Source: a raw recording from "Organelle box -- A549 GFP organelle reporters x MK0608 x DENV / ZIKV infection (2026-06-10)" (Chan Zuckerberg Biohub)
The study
Live A549 human lung adenocarcinoma cells carry one GFP organelle marker and one mCherry virus reporter. Wells combine MK-0608, a chemical inhibitor of viral genome replication, or its solvent DMSO with no infection, dengue or Zika virus.

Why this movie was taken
It is one of 9 fields of the uninfected, MK-0608 (30 µM) condition, a no-virus comparison for the dengue wells; nobody chose it for what it shows. Top left: GFP-SEC61B, marking endoplasmic reticulum. Top right: label-free phase, one plane. Bottom left: mCherry pAL40, a dengue infection sensor; from general knowledge, such sensors are anchored in the endoplasmic reticulum and move into the nucleus once viral protease cuts them. Bottom right: merge, GFP green, mCherry magenta. Spinning-disk confocal, 0.352 µm per pixel. Only 3 frames, at 0, 6 and 12 h after the first; later frames had no cells in focus and were cut. Cells can move, divide or detach unseen between frames. GFP is a maximum projection that may not span the whole cell depth. Fluorescence is reduced in size, gamma 0.7, fixed contrast, and can saturate; bleaching, drift and focus are uncorrected.

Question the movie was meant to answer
Without virus but with MK-0608, do the endoplasmic reticulum marker, the sensor's distribution and the cells' appearance change over 12 h, and if so how?

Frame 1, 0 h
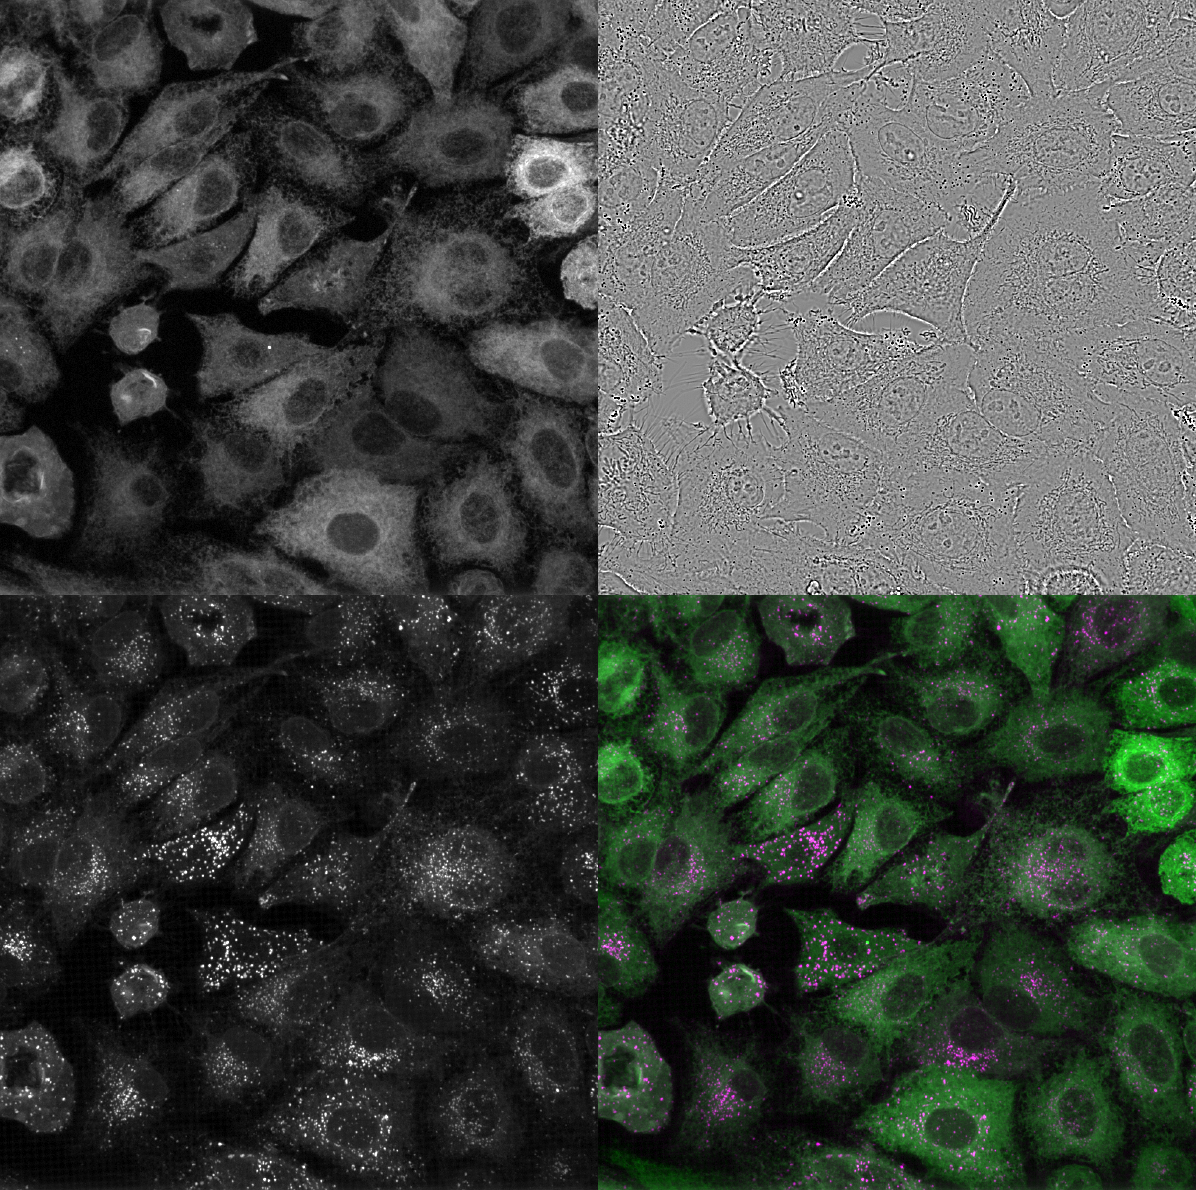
These A549 lung epithelial cells are exposed to a polymerase inhibitor that has no viral target here, so the field probes what MK-0608, and culture itself, does to the host cell. MK-0608 is known from other work as a nucleoside analogue that stops viral RNA synthesis. SEC61B belongs to the translocon, which passes new proteins into the endoplasmic reticulum (ER). The dengue sensor should stay on the ER, because only viral protease would free its mCherry to enter the nucleus.

At this point the cells look healthy: most are flat and well spread, leaving about a tenth of the field open, with nucleoli visible in phase. SEC61B fills a fine network thinning toward the cell edges and rims the nuclei, as expected of continuous ER and nuclear envelope; its level varies between cells, probably through unequal expression. The sensor is uncleaved as far as its location tells, since most nuclei are dimmer than the cytoplasm around them. It gives a faint ER-like haze, but its strongest signal lies in puncta, often clustered beside the nucleus and mostly lacking matching SEC61B enrichment. These are probably lysosomes holding degradation-resistant mCherry, though aggregates are possible.

The cells are cycling. One at the upper edge and one at the left margin are probably in mitosis: they have no nuclear rim, and SEC61B and sensor haze surround an irregular clear zone that holds rod-like, chromosome-like bodies in phase. In other human cells, ER is packed outside a membrane-free zone around the spindle (PMC9066052). Two small, neighbouring rounded cells with fine retraction fibres are probably daughters respreading after division; stressed, detaching cells could look similar.

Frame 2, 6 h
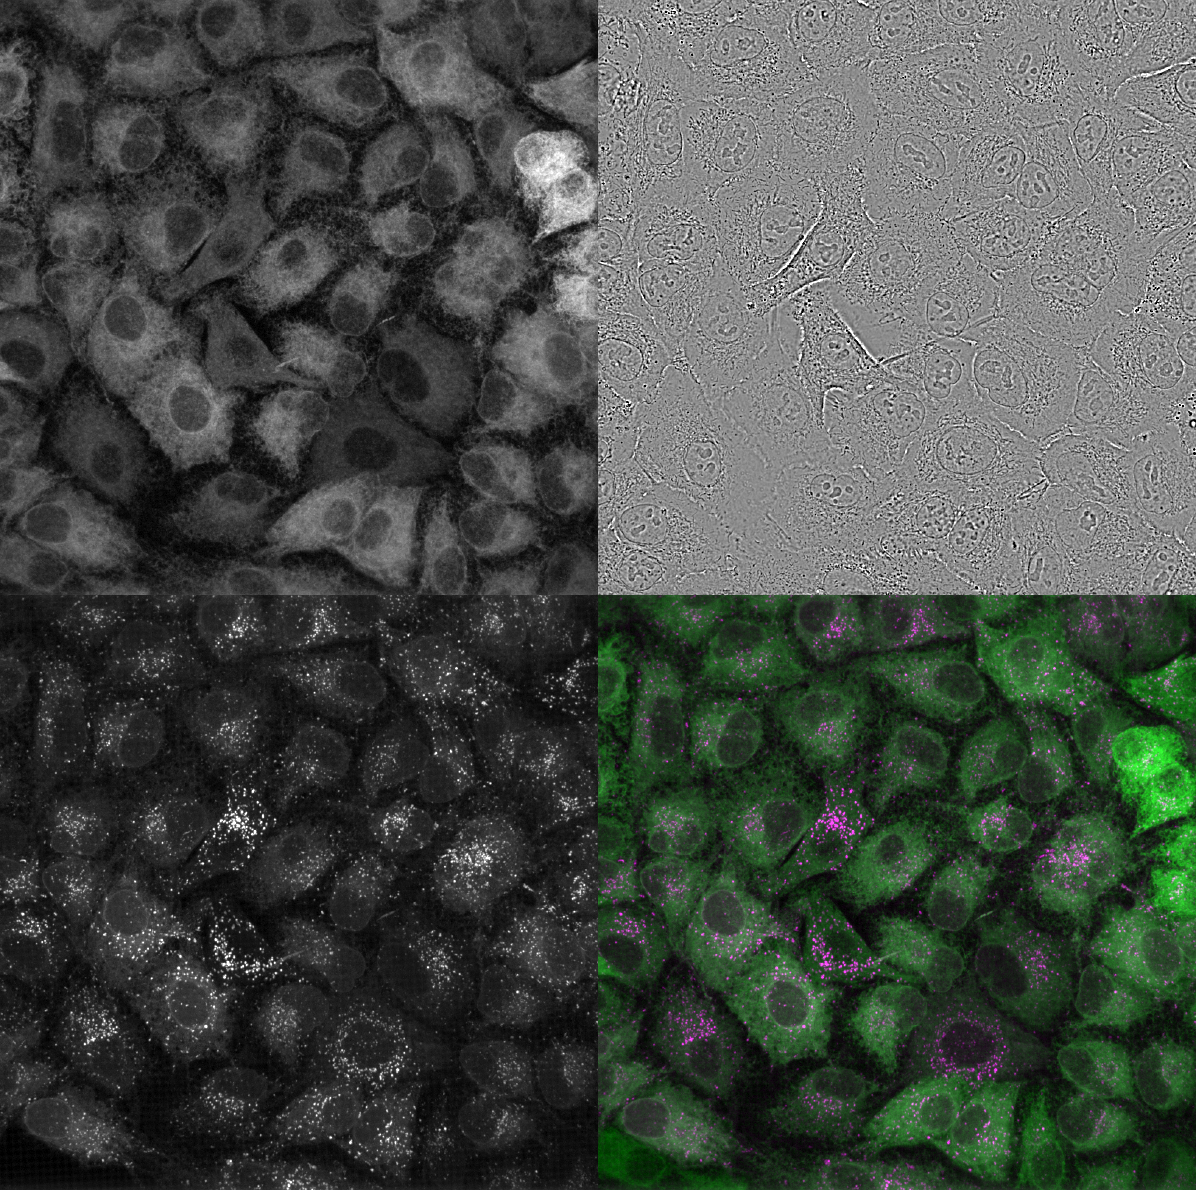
The A549 cells close their layer over these 6 h with MK-0608 present, by spreading, division and probably some migration, so the drug shows no obvious acute toxicity here. Open space falls from about a tenth of the field to about 1%, and the cells in view rise from about 46 to 58. Two flat cells with similar SEC61B levels lie near the former place of the two small rounded cells. This favours respreading daughters over dying cells, though identity across 6 h is uncertain. Lower in the field, two adjoining cells with smaller nuclei replace one large SEC61B-rich cell, probably after a division between frames. No cell now shows the ER-free zone of mitosis, so the two mitotic cells of 0 h have left that state; two flat cells with matching SEC61B near the upper one's place may be its daughters. Many cells are more compact and less elongated, as expected of a layer filling up.

The ER keeps its fine network and nuclear rim, without gross collapse or swelling. The rim now follows clefts and lobes in several nuclei; folding under crowding or imperfect divisions could cause this, and uninfected cells in DMSO also have such nuclei.

Nuclei gain no sensor, consistent with no viral protease. The sensor puncta are rearranged from cell to cell: in one SEC61B-poor cell a compact cluster on one side of the nucleus becomes a ring around it. Their typical spread within cells does not change, so there is no general movement toward the nucleus.

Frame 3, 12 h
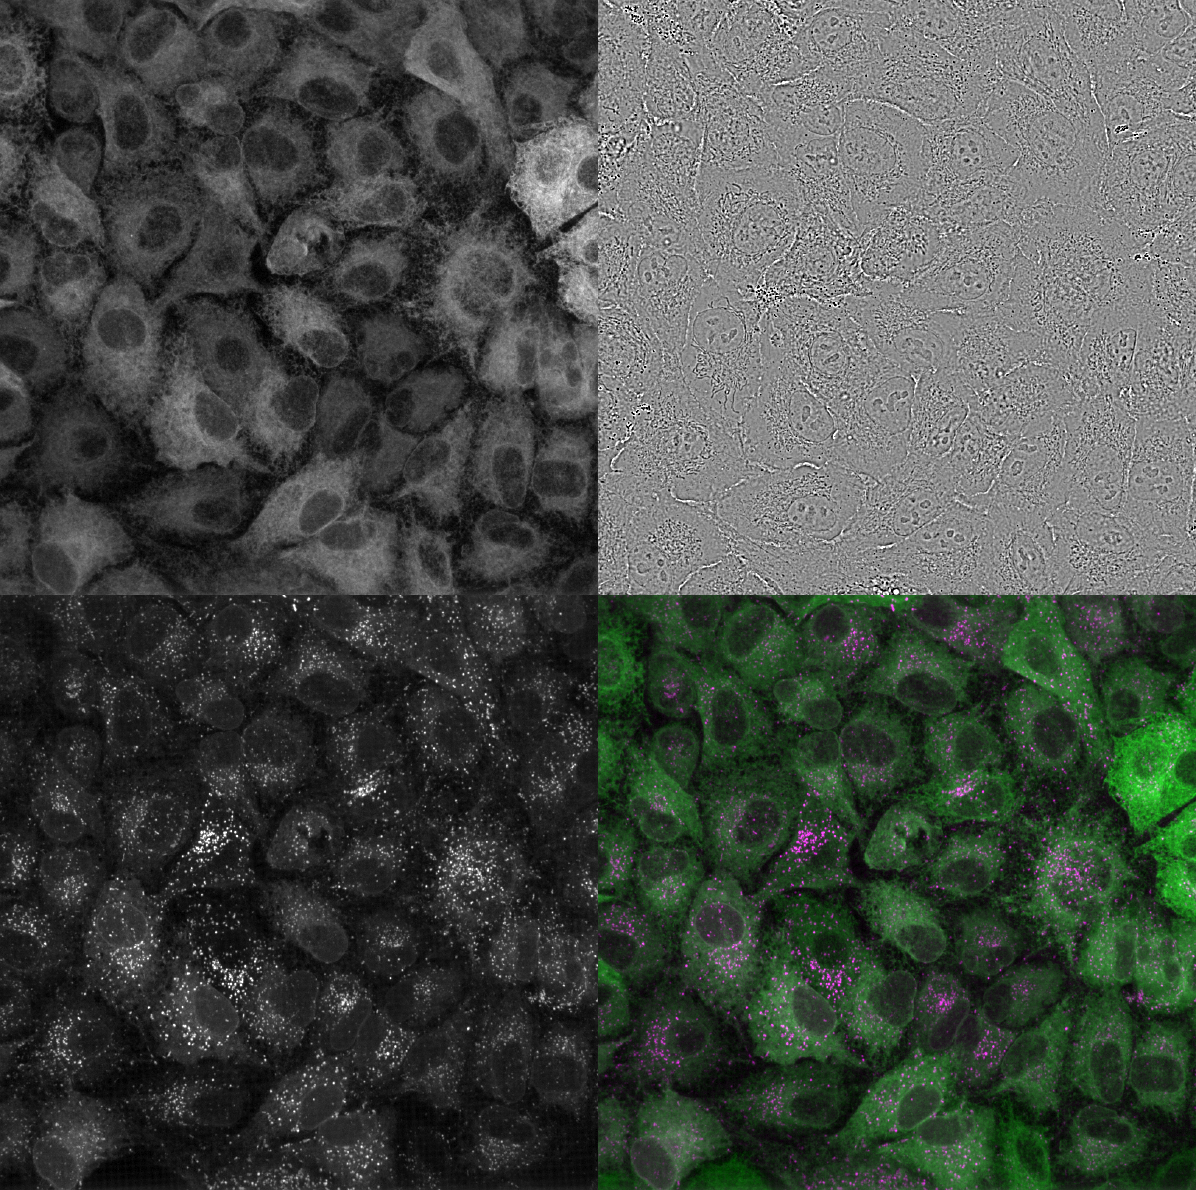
The A549 layer, already closed at 6 h, now changes by division and rearrangement after 12 h with MK-0608. The number of cells in view is about the same as at 6 h, although two large, SEC61B-poor cells right of centre appear to have become two pairs of smaller ones, each pair keeping the low SEC61B level, as daughters would; other cells have probably moved out of view. The perinuclear ring of sensor puncta in one is replaced by separate clusters in its likely daughters, suggesting the puncta were shared out.

One cell near the centre is probably in mitosis: its SEC61B is folded around irregular voids that the sensor haze shares, it lacks a clear nuclear rim, and in phase the main void holds rod-like, chromosome-like bodies, as in the mitotic cells at 0 h. This fits ER being kept off the spindle and chromosomes (PMC9066052). Early damage is less likely, and uninfected cells in DMSO show the same form, so it is no sign of drug toxicity.

Elsewhere the ER keeps its network and nuclear rim, and several nuclei are still lobed. Nuclei stay dim for sensor, so protease-like cleavage remains absent. The brighter puncta lie slightly farther apart within their cells, most clearly in the large cell with a lobed nucleus, where they spread from between the lobes. Changing cell shape could explain this without a drug effect.

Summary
A549 cells make membrane and secretory proteins at ER translocons, which SEC61B marks. The uncleaved dengue sensor should stay on the ER, because no viral protease is present to free its mCherry into the nucleus. MK-0608 has no viral polymerase to block here, so the field reports on the host cell alone.

At 0 h most cells are spread, about a tenth of the field is open, two cells are probably in mitosis, and two small rounded cells lie in a gap. By 6 h only about 1% is open and the cells in view have risen from about 46 to 58. Two flat cells are probably the rounded ones, respread after division, and a likely division has replaced one large SEC61B-rich cell with two. By 12 h the count is about the same, two SEC61B-poor cells have probably divided, and another cell is probably in mitosis. No single cell was followed through a whole division.

Throughout, the ER keeps a fine network and nuclear rim in nearly all interphase cells, nucleoli stay visible, and nuclei stay dim for sensor. Sensor puncta move and regroup differently from cell to cell.

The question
Largely, no drug-specific change is seen. All three frames show the SEC61B network preserved in most cells and no shift of sensor into nuclei, so the sensor gives no sign of false activation; in a dengue-infected field with DMSO, the same sensor fills most nuclei by the third and fourth frames. The cells become more compact, mainly by 6 h, as expected of a closing layer, and several nuclei look lobed at 6 and 12 h. Sensor puncta show no general gathering near the nucleus. There is no widespread rounding or loss.

Two uninfected DMSO fields also close their layer, keep the ER network and contain lobed nuclei and cells with mitotic ER-free zones, without a nuclear shift of sensor. These changes therefore need no drug effect. The DMSO fields come from one well, so the drug cannot be called harmless. The time of drug addition is not given, so 0 h may not be an untreated baseline. Small changes in ER amount or growth rate would escape one field with three frames.

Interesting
1. Sensor puncta mostly lack SEC61B enrichment, and a few SEC61B-poor cells are very rich in them. Lysosomal turnover of the sensor is likely, since mCherry fluorescence persists in lysosomes (PMC3931630); aggregates remain possible. The puncta could confuse automated infection scoring. LAMP1 staining, or blocking lysosomal acidification, would test this (moderate confidence).

2. One large cell with a lobed or multiple nucleus appears to persist through all three frames without dividing, its puncta gathered among the lobes and more dispersed at 12 h. It is probably polyploid after a failed division, and was so from 0 h (moderate confidence). Smaller cells with lobed nuclei, at 6 and 12 h, may instead have nuclei folded by crowding. DNA staining and frequent imaging would separate these and show whether such cells can divide.

3. The cell with SEC61B folded around voids at 12 h, and two cells at 0 h, at the upper edge and left margin, are probably in mitosis: rod-like, chromosome-like bodies lie in the voids in phase. Other work places the spindle in a membrane-free zone with ER packed outside it (PMC9066052). The same form occurs in DMSO, so it is not a drug effect (good confidence). A chromatin marker would confirm it, and mitotic counts against DMSO would show whether MK-0608 slows division.

